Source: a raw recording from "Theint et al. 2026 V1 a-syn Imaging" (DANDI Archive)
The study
Lewy body dementias involve alpha-synuclein aggregates in cortical neurons and impaired visual perception. The authors inject primary visual cortex (V1) of Thy1-jRGECO1a mice with alpha-synuclein pre-formed fibrils, which seed aggregates, or a control solution, then image the awake mice through a cranial window over the following months, at rest and during visual stimulation.

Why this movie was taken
It is one of many recordings collected to measure neuronal activity; it was not chosen for what it shows and may be uneventful. Mouse 408, awake and head-fixed, faces a black screen 3 months after injection; the file does not say which injection it got. Two-photon imaging, upper layers of V1. Left: jRGECO1a fluorescence, brighter when neurons and their processes fire; it does not report aggregates. Right: same field, rise above each pixel's 30th percentile in this clip (black 0%, white +82%), smoothed; faint flickering grain is photon noise. Raw rate 10 Hz, 4 frames averaged, so 0.4 s per frame; 59.6 s excerpt of a longer recording. Pixels 1.1 µm. Frames were rigidly aligned; motion in depth and bleaching are uncorrected. The picture may be rotated or mirrored.

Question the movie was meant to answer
What spontaneous activity do neurons in this field show, when and where, without a visual stimulus?

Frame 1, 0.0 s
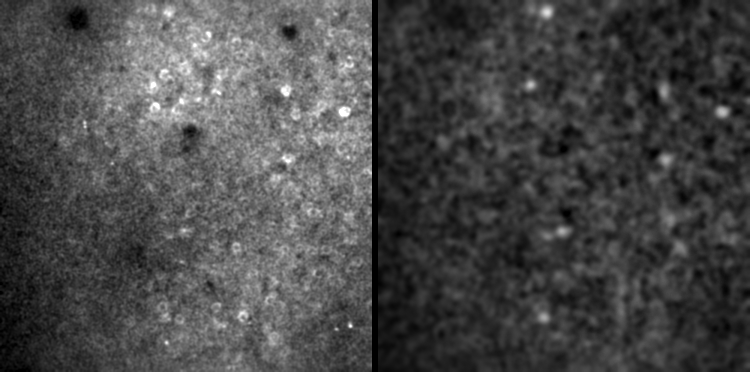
Layer 2/3-type cortical neurons of V1 carry jRGECO1a here, mostly excitatory pyramidal cells in Thy1 lines. When a neuron spikes, calcium enters through voltage-gated channels, binds the sensor and brightens it. In V1 of anesthetized Thy1-jRGECO1a mice the signal halves about 110 to 180 ms after the last response peak (PMC6181368), so each 0.4 s frame blends neighbouring spikes, and a cell that stays bright for several frames has probably kept firing. Many somata appear as rings because the sensor carries a nuclear export signal and stays out of the nucleus. The diffuse glow between them is neuropil, the mesh of dendrites and axons, and the round dark gaps are probably blood vessels, which lack sensor.

With only a black screen in view, firing should come mainly from recurrent cortical input, thalamic drive and arousal or movement. Alpha-synuclein aggregates could alter that balance, but the injection is unknown and this sensor cannot show them.

The excerpt opens in an active moment: neuropil across the field stands about 18% above its own baseline, and about half a dozen somata rise further, including a bright filled cell near one edge, while most ringed cells rise no more than the neuropil around them. These scattered cells have probably fired recently, and shared input may be driving the mesh, though one frame cannot give the onset. Resting brightness alone is not activity, since expression and focus also set it.

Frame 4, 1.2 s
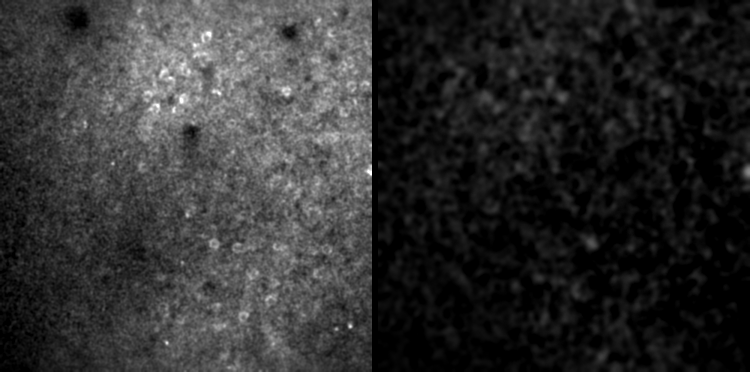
The activity that opens the excerpt peaks as a field-wide event, then collapses within about a second. At 0.4 s neuropil reaches about 26% above baseline everywhere, and three neighbouring somata in the cluster beside the central vessel rise together above it. Broadly shared synaptic input is likely, perhaps with arousal; in other work, V1 neuropil pools the axons and dendrites of many neurons and stays coherent over at least 200 µm (PMC5519560). By 0.8 s neuropil is at about 15%, part of the cluster is still raised, and a separate neuron farther from the vessel brightens strongly from near the level of its surroundings, probably with a short burst of spikes. The bright filled cell from the first frame has faded.

At 1.2 s nearly all of these cells and the neuropil drop together, leaving one newly bright spot at the field's edge. The strong neuron loses most of its rise within one frame, though its ring is still visible, as expected when a brief burst ends and this fast sensor follows calcium clearance. The same somata and vessels stay in view throughout, so the fall more probably means that synaptic input and firing ended than that the brain shifted in depth.

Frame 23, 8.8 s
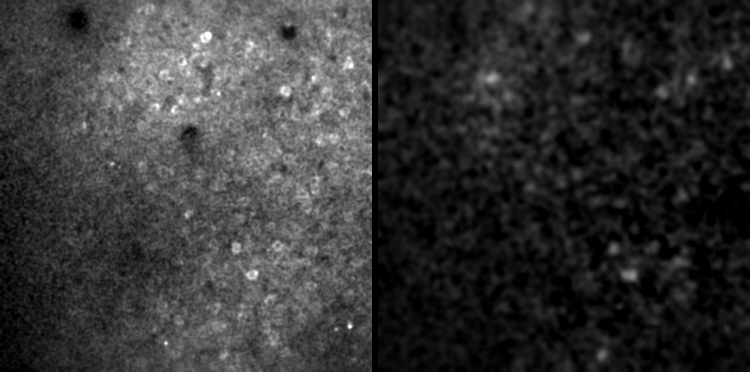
The network falls nearly silent and then resumes sparse firing, with the active cells changing from second to second. At 1.6 s neuropil is about 9% below baseline and only one soma is raised. At 2.4 s a close pair of somata and several scattered cells are active, and by 3.6 s almost nothing stands above baseline, probably because shared synaptic drive is briefly low.

About ten somata rise together at 4.0 s, and by 4.4 s two on the cell-rich side dominate, each nearly 70% above its surroundings, probably through bursts of spikes. By 4.8 s both have faded and other cells stand out. One of the two bursts again at 7.6 s, slightly more weakly, so the same neuron can be recruited repeatedly within seconds. It is nearly back to baseline at 8.8 s, while two neighbours are modestly raised; that need not mean it drove them.

A site beside the bright cluster behaves differently: it is faintly raised from 6.0 s, stronger at 7.6 s, then ringed by a diffuse glow at 8.8 s. No sharp soma matches it, so local neuropil or an out-of-focus cell with sustained or repeated firing is likely.

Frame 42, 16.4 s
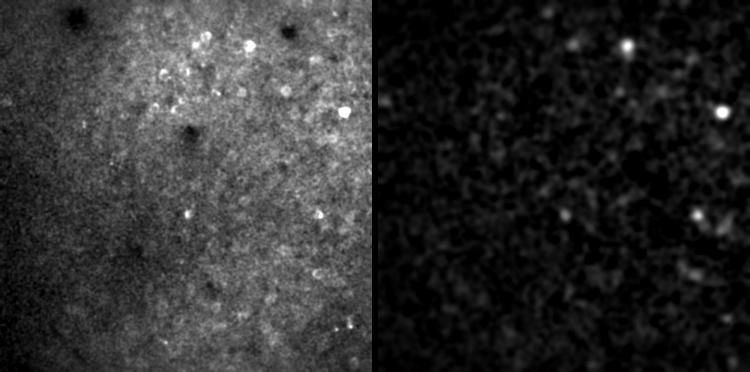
V1 keeps its sparse pattern, with a few strong bursts, and one neuron fires in two separate episodes. After a lull at 11.2 s, when neuropil is also low, two well-separated neurons are strongly raised at 12.8 s along with several weaker cells and slightly lifted neuropil. A brief shared input could have recruited them; one of the pair already burst at 4.4 s.

Both are back near baseline by 14.0 s, when a neuron near the field's edge, the filled cell of the first frame, is strongly raised while neuropil is low. That cell-specific rise is probably a burst of spikes, because field-wide dimming or brightening cannot explain it. The same cell stays strong at 14.4 s, is down by 15.2 s and is strong again from 15.6 to 16.4 s. The gap means renewed firing rather than one slowly decaying calcium signal. By then another soma, near the bright cluster, is also strong, and two others have kept modest rises from 15.2 s, probably by continuing to spike.

The diffuse glow beside the cluster was gone by 10.0 s, so that activity was transient.

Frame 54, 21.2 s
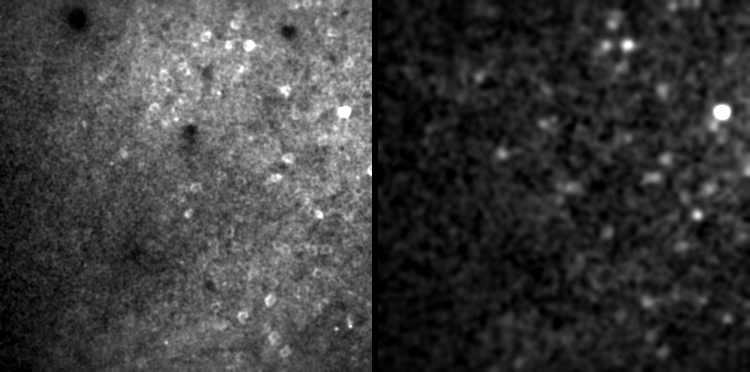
V1 gathers its sparse firing into two broader events separated by a lull, and they recruit partly different neurons. The first builds over about a second: several somata are raised at 17.2 s, more at 17.6 s, and about ten together at 18.0 s, including a strongly active cell and its close neighbour, probably through shared recurrent input or arousal. Most fade by 18.8 s, and at 19.6 s little stands above baseline.

The edge neuron with two earlier episodes sits out the peak at 18.0 s, rises modestly as that event fades, and does so again at 20.4 s. It is then strong at 20.8 s and at 21.2 s rises at least as far as before, which suggests another burst rather than lingering calcium. A second neuron, deeper in the same side of the field, is also repeatedly active (16.4, 18.0, 20.4 and 21.2 s).

At 21.2 s a dozen or so somata stand out and neuropil reaches about 12% above baseline, the broadest recruitment since the opening event, consistent with more widespread synaptic input and firing.

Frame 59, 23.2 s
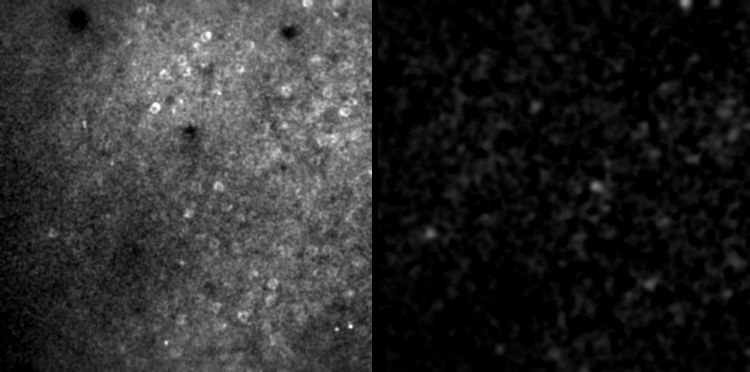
The broad event turns over its active cells while shared drive persists, then ends in a lull. The edge neuron stays very strongly raised at 21.6 s, is weaker but still prominent at 22.0 and 22.4 s, lingers at 22.8 s, and is near baseline at 23.2 s, with its ring still visible. Calcium clearance alone should take only a fraction of a second with this sensor, so a decline spread over more than a second probably means that spiking continued at a falling rate.

Other neurons take turns: several near the same side of the field rise at 21.6 s, two distant cells on the opposite side at 22.4 s, and a single soma at 22.8 s. Two somata at the field's border stay strongly raised through 22.4 and 22.8 s, and one of them is still up at 23.2 s, suggesting sustained firing.

Neuropil eases at 22.0 s, lifts again to about 12% above baseline at 22.4 to 22.8 s, then drops sharply at 23.2 s along with nearly all the somata. Synaptic drive shared across the field could rise and end this way, perhaps with a change in arousal.

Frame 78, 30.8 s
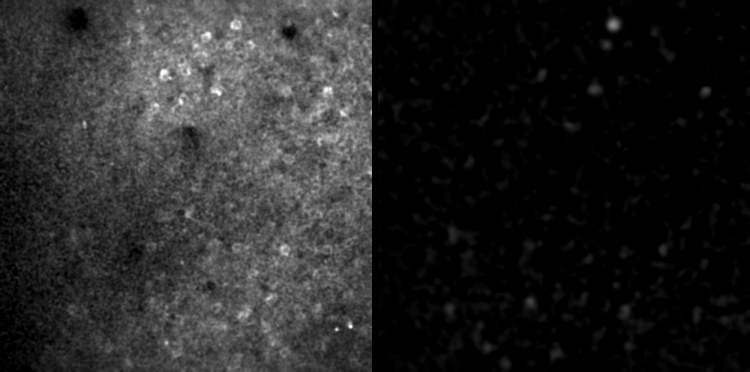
V1 keeps passing sparse firing between different neurons, with repeated activity in a few, and ends in a lasting lull. A neuron near the upper vessel and a few scattered somata are raised at 24.0 to 24.4 s, then nearly everything is quiet at 24.8 s. A neuron at the border is raised at 25.6 s and more strongly at 27.2 s, which suggests sustained or repeated firing. In between, at 26.4 s, the cell-rich-side neuron that was active through the 18.0 and 21.2 s events fires again. Neuropil and several weaker cells lift at 26.8 to 27.2 s, probably through shared synaptic input, and an adjacent pair is active at 28.4 s.

At 29.6 s one neuron to the side of the central vessel brightens far above its neighbours, having been near baseline at 28.4 s. So local a rise is probably a burst of spikes; the same cell led the event at 18.0 s. It is mostly down by 30.0 s and near baseline by 30.8 s, consistent with calcium clearance.

Neuropil drops almost everywhere at 30.0 s and stays low through 30.8 s, when only a few somata are raised, mainly around the bright cluster. Shared synaptic drive has probably lapsed; the quiet lasts longer here than at 24.8 s, though neuropil does not fall as low as at 1.6 s.

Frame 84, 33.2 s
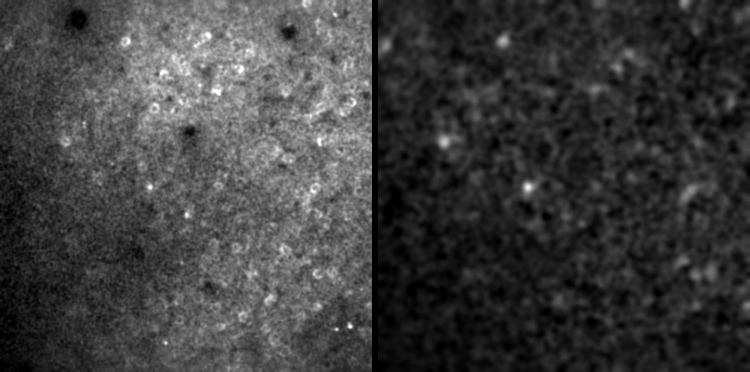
V1 breaks its lull with one strong burst, falls nearly silent again, and ends in a broad rise. Almost nothing is above baseline at 31.2 s. At 31.6 s a neuron at the field's border, above the bright cluster, becomes by far the strongest cell, probably through a burst of spikes, while a few scattered somata rise modestly. It is the border neuron active at 25.6 and 27.2 s, now much stronger. It stays strong at 32.0 s, when an adjacent soma joins and neuropil lifts; shared input is possible, but one need not drive the other. By 32.4 s only faint traces of the pair remain and neuropil has collapsed.

Neuropil recovers from 32.8 s and is raised almost everywhere at 33.2 s, by about 13%, with a different set of bright cells. The most prominent are a compact cell below the central vessel and somata on the dim side of the field, which rarely stand out. Synaptic drive shared across the field is the likeliest cause. Movement-related arousal could supply it, but nothing here reports what the mouse was doing.

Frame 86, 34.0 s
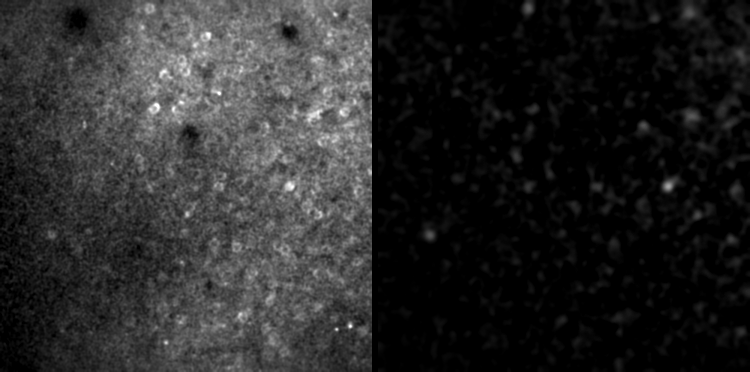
V1's broad rise lasts under a second, and the network drops back to a few active cells. Neuropil already weakens at 33.6 s and is back at baseline almost everywhere by 34.0 s. The two raised somata on the vessel-poor, dim side of the field fade in the first 0.4 s, while a small, compact cell below the central vessel stays strong through 33.6 s, probably from continued or repeated spiking.

That compact cell then nearly vanishes by 34.0 s, even in raw fluorescence. Its resting signal is dim, and the sensor follows calcium closely enough to lose most of a rise within one 0.4 s frame, so the end of a burst is explanation enough. The near-simultaneous loss of neuropil suggests that the input these cells shared also ended.

Against this dimming, a soma on the cell-rich side brightens and looks filled at 34.0 s, which fits a new burst; it is one of the cells that burst at 4.4 and 12.8 s. Rings in the bright cluster are sharp yet barely above baseline, so their brightness there is not evidence of firing.

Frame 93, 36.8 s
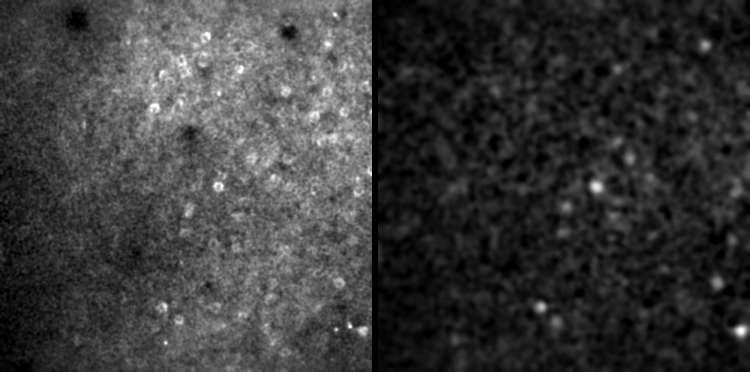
V1 comes out of its lull in two steps, first with scattered firing and then with a stronger, partly synchronous event. Almost nothing stands above baseline at 34.4 s, and the soma that looked filled at 34.0 s has faded to a trace. As neuropil recovers at 34.8 s, three other somata are raised, one close to that soma. At 35.2 s a largely different and more numerous set follows, strongest in a soma near the border, and activity is low again by 35.6 to 36.0 s.

At 36.4 s neuropil lifts and several widely spaced neurons rise, most strongly one below the central vessel and one at the field's corner, probably through bursts under shared input. The corner cell was already raised at 36.0 s, so the onsets are not all simultaneous. Both stay strong at 36.8 s, although neuropil keeps climbing while the corner cell weakens, so somatic bursts and the pooled signal do not peak together. With a sensor this fast, their persistence suggests continued spiking. A third cell, near the upper vessel on the cell-rich side, fades.

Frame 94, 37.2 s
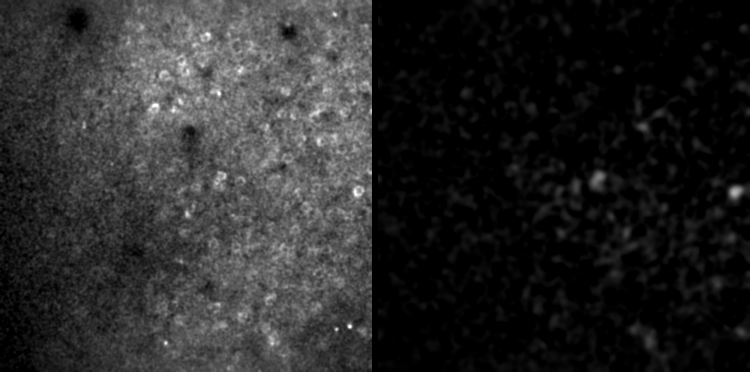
V1's partly synchronous event ends within one frame: the corner neuron and the cell near the upper vessel fall almost to baseline, and neuropil drops from about 11% above baseline to baseline across the field. Shared synaptic drive has probably ended. This sensor can lose most of its signal within 0.4 s of the last spikes, and the vessels and resting somata keep their places, so a real stop in firing accounts for the drop.

Below the central vessel, the strongly active soma gives way to a weaker, elongated signal slightly closer to the vessel, where a different ring is visible. This is probably a neighbouring cell, about one soma diameter away, that fired modestly, perhaps mixed with residual signal from the first. Activity need not have passed directly from one to the other.

Against the dimming, a neuron at the field's border, only weakly raised at 36.8 s, becomes the strongest cell, which fits a new burst of spikes. Its rise while neuropil falls shows that single cells can fire independently of the field-wide drive.

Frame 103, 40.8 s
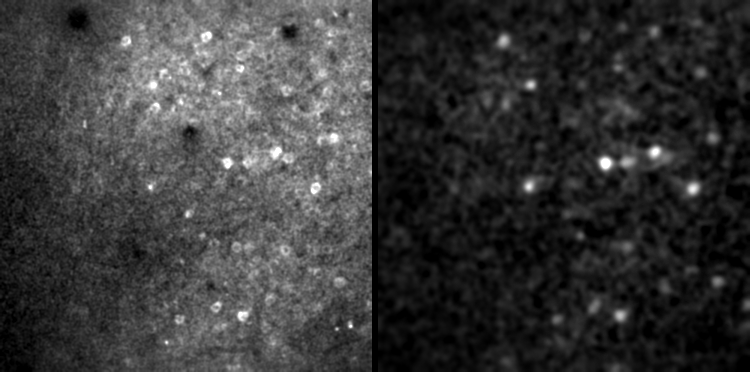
V1 goes from one cell's burst through a deep lull to a broad set of strong, discrete rises, with some neurons active twice. The border neuron strengthens further at 37.6 s, supporting a burst, then is gone by 38.4 s, when a nearby soma is strong and an adjacent pair beside the central vessel is modestly raised. All three are silent from 39.2 to 40.0 s but raised again at 40.8 s, one of the pair now the strongest cell.

Recurrent connections or a common input could reactivate such a group, since the three rose together both times and neuropil was lifted on both occasions. Two coincidences in a few seconds are suggestive, not proof of an ensemble.

Firing also builds before this peak. At 40.0 s three scattered cells are weakly raised; by 40.4 s about ten somata are active, before neuropil reaches its own peak at 40.8 s. The compact cell below the central vessel that burst at 33.2 s is the strongest early in this build-up. Another neuron, one that burst at 4.4 and 7.6 s, bursts at 40.0 s and is near baseline by 40.8 s, so it takes part only at the start.

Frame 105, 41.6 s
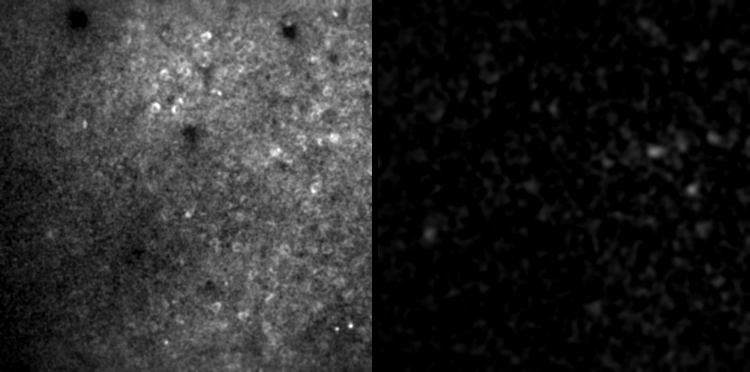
V1's broad event ends in two steps, with a few neurons on the cell-rich side outlasting the rest. By 41.2 s neuropil has fallen, and the raised somata around the bright cluster and in the lower field are weak or gone. The strong neuron beside the central vessel and another farther out on the same side stay high, and since this sensor should clear in a fraction of a second, they have probably gone on spiking. A third on that side stays at least as strong, and a nearby soma that was only weakly raised now joins them. Recruitment is therefore spread over at least 0.4 s.

By 41.6 s only traces remain, in two of these cells. The neuron beside the vessel loses nearly all of its rise within this one frame, as expected once its spikes stop, and neuropil is at baseline. Somatic firing has thus outlasted the pooled input signal by about half a second, which recurrent excitation among these neighbours could support, though this is a guess.

Against the dimming, a soma on the dim side is weakly raised at 41.2 s and still faintly so at 41.6 s, probably from modest spiking.

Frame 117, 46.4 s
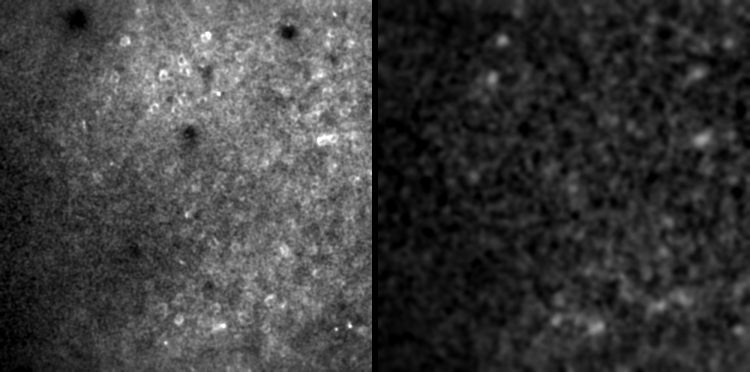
V1 alternates between brief active moments and lulls, and each active moment recruits a mostly different handful of neurons. At 42.4 s one neuron on the cell-rich side becomes by far the strongest while neuropil lifts. It is near baseline by 43.2 s with its ring still visible, so a burst followed by calcium clearance is likely. By then another neuron near the field's corner, one in the bright cluster and one below the central vessel are raised.

After a lull at 44.0 s, three widely spaced somata rise at 44.8 s. At 45.6 s only a soma near the upper vessel is weakly raised, as neuropil falls again.

At 46.4 s neuropil rises to about 13% above baseline and many cells rise weakly, including a patch in the lower field. An adjacent pair on the cell-rich side, faintly outlined at 45.6 s, brightens too, probably from firing. So broad and weak a lift fits synaptic drive shared across the field, possibly with arousal, more than bursts in a few cells.

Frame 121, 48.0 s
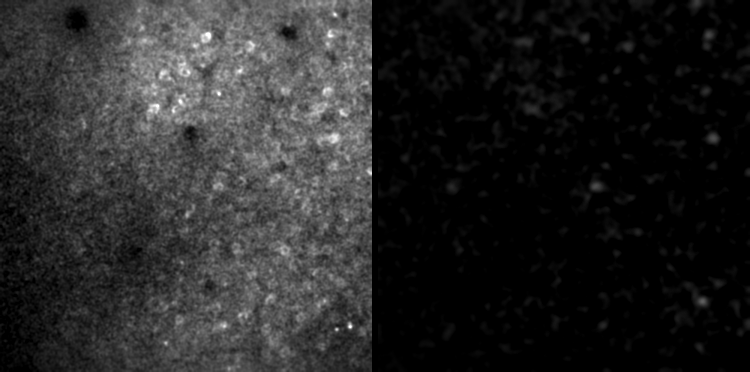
V1 produces two strong single-cell bursts about a second apart, then drops into another lull. At 46.8 s a neuron in the lower part of the cell-rich side, visible mainly as a faint ring at 46.4 s, fills in and becomes by far the strongest cell, while the earlier weak rises in the lower field and in the adjacent pair are fading. It is the cell that burst at 4.4, 7.6 and 40.0 s. It weakens stepwise at 47.2 and 47.6 s and is near baseline at 48.0 s with its ring still visible. Clearance alone should be faster than this, so a burst that tails off with a few later spikes fits better.

At 47.6 s a second neuron, between the bright cluster and the upper vessel, bursts as several cell-rich-side somata and the neuropil rise, perhaps through shared input. By 48.0 s nearly all of this has gone and neuropil is just below baseline. The second neuron's ring remains and the field's other somata and vessels keep their places, so so fast and wide a fall probably means that shared drive and firing stopped together.

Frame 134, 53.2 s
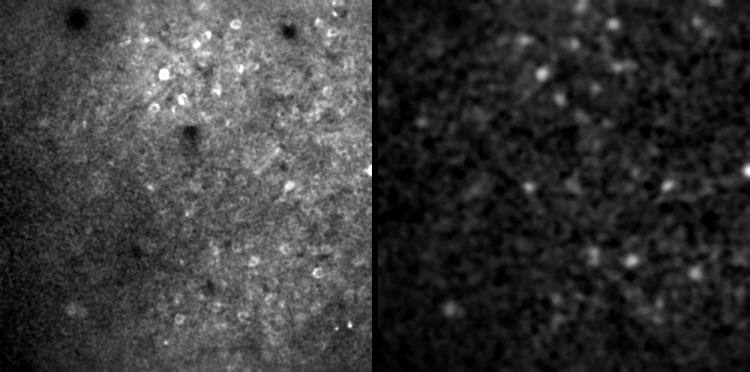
V1 moves through two active spells separated by near-silence, with one neuron strongly active in both. After one weak rise at 48.8 s, that cell-rich-side neuron bursts at 49.2 to 49.6 s as several neighbours rise, perhaps through shared input. At 50.0 s it is fading and two other neurons take over, one at the field's border and one below the central vessel, each about 70 to 80% above its surroundings. The border cell stays strong at 50.4 s. Only one or two somata are raised from 50.8 to 51.6 s.

The first neuron bursts again at 52.4 s while neuropil stays near baseline, is as strong at 52.8 s, and is weaker at 53.2 s. Renewed firing fits best, and since it also burst at 4.4, 12.8, 17.2 and 34.0 s, it is one of the most often active cells here. Within the bright cluster, different neurons take turns, at 50.4, 52.4 and 53.2 s.

At 53.2 s neuropil lifts almost everywhere, to about 10% above baseline, and a dozen or so somata rise, including one on the dim side, with a border cell strongest. Shared synaptic input is the likely cause, possibly with arousal.

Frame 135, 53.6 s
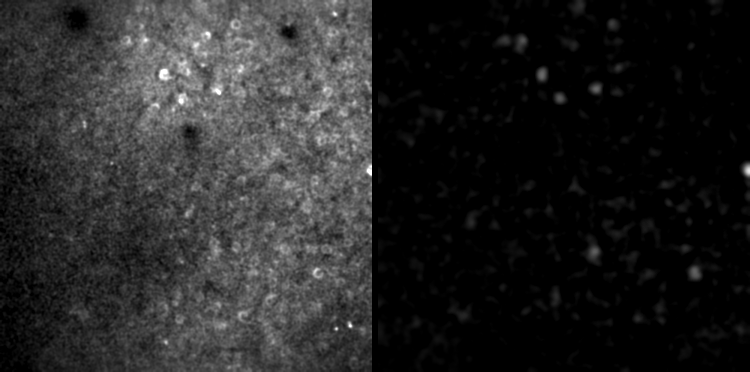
V1's broad rise ends within one 0.4 s frame, leaving the border neuron and a few somata, mostly in the bright cluster, above baseline. The border cell stays by far the strongest; with so fast a sensor it has probably gone on spiking.

Neuropil falls almost everywhere, from about 10% above baseline to slightly below it. The strongly raised neuron on the cell-rich side and one in the lower field lose their signal, and the dim-side soma fades too. The loss is no faster than calcium can clear once spikes stop, and the field's vessels and resting somata are unchanged, so shared drive has probably ended and most of the cells it recruited have fallen silent.

In the bright cluster, two somata weaken but remain raised, while a third, faint at 53.2 s, strengthens slightly against the dimming. Modest new spiking is likely there, so this group goes quiet later than the rest of the field.

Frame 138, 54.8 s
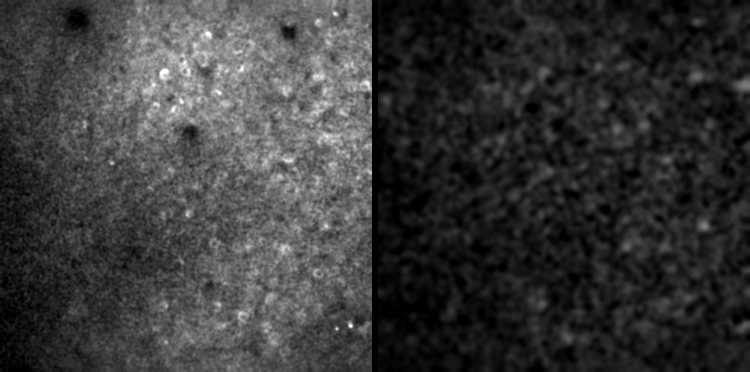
V1 passes through one of its deepest lulls, then recovers mainly as a diffuse rise in neuropil rather than as strong single-cell bursts. At 54.0 s neuropil is about 8% below baseline and almost nothing stands out: the border neuron is reduced to a trace and the active somata of the bright cluster have faded, though several rings there remain visible. With resting cells still in view, this is probably a real pause in both firing and shared synaptic input.

Neuropil returns at 54.4 s and reaches about 11% above baseline by 54.8 s, almost everywhere, suggesting renewed synaptic drive spread over many axons and dendrites, possibly with arousal. A soma on the dim side, also raised at 53.2 s, is weakly raised at 54.4 s and not at 54.8 s. One on the cell-rich side is faint at first and stronger at 54.8 s, when a different border site and a few other cells also rise modestly. So large a pooled signal with so few strong somata means that much of this drive need not come from, or bring to strong firing, the neurons in this plane.

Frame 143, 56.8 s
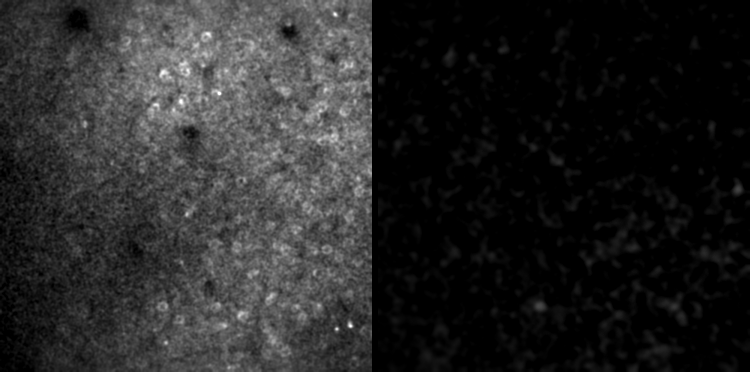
V1 passes sparse firing through several neurons, then a broad rise collapses into a lull. As the diffuse neuropil rise fades at 55.2 s, a cell-rich-side soma near the upper vessel stands out. At 55.6 s a neuron well below the central vessel becomes the strongest cell while neuropil stays low. That suggests a burst, and its loss by 56.0 s fits a brief one; the same cell fired strongly at 50.0 s.

At 56.0 s neuropil lifts in the upper half of the field, by about 5%, while the lower half stays at baseline, and by 56.4 s both halves are raised by about 10%. A soma beyond the bright cluster is raised in both frames, probably from sustained firing, and several lower-field somata, including a close pair, join at 56.4 s. Shared input or arousal could recruit them. The uneven start suggests that the drive reached one part of the local network before the other, though two frames cannot show a travelling wave.

By 56.8 s nearly all signal is gone. One active lower-field neuron keeps its ring and a faint trace, so its firing probably did subside.

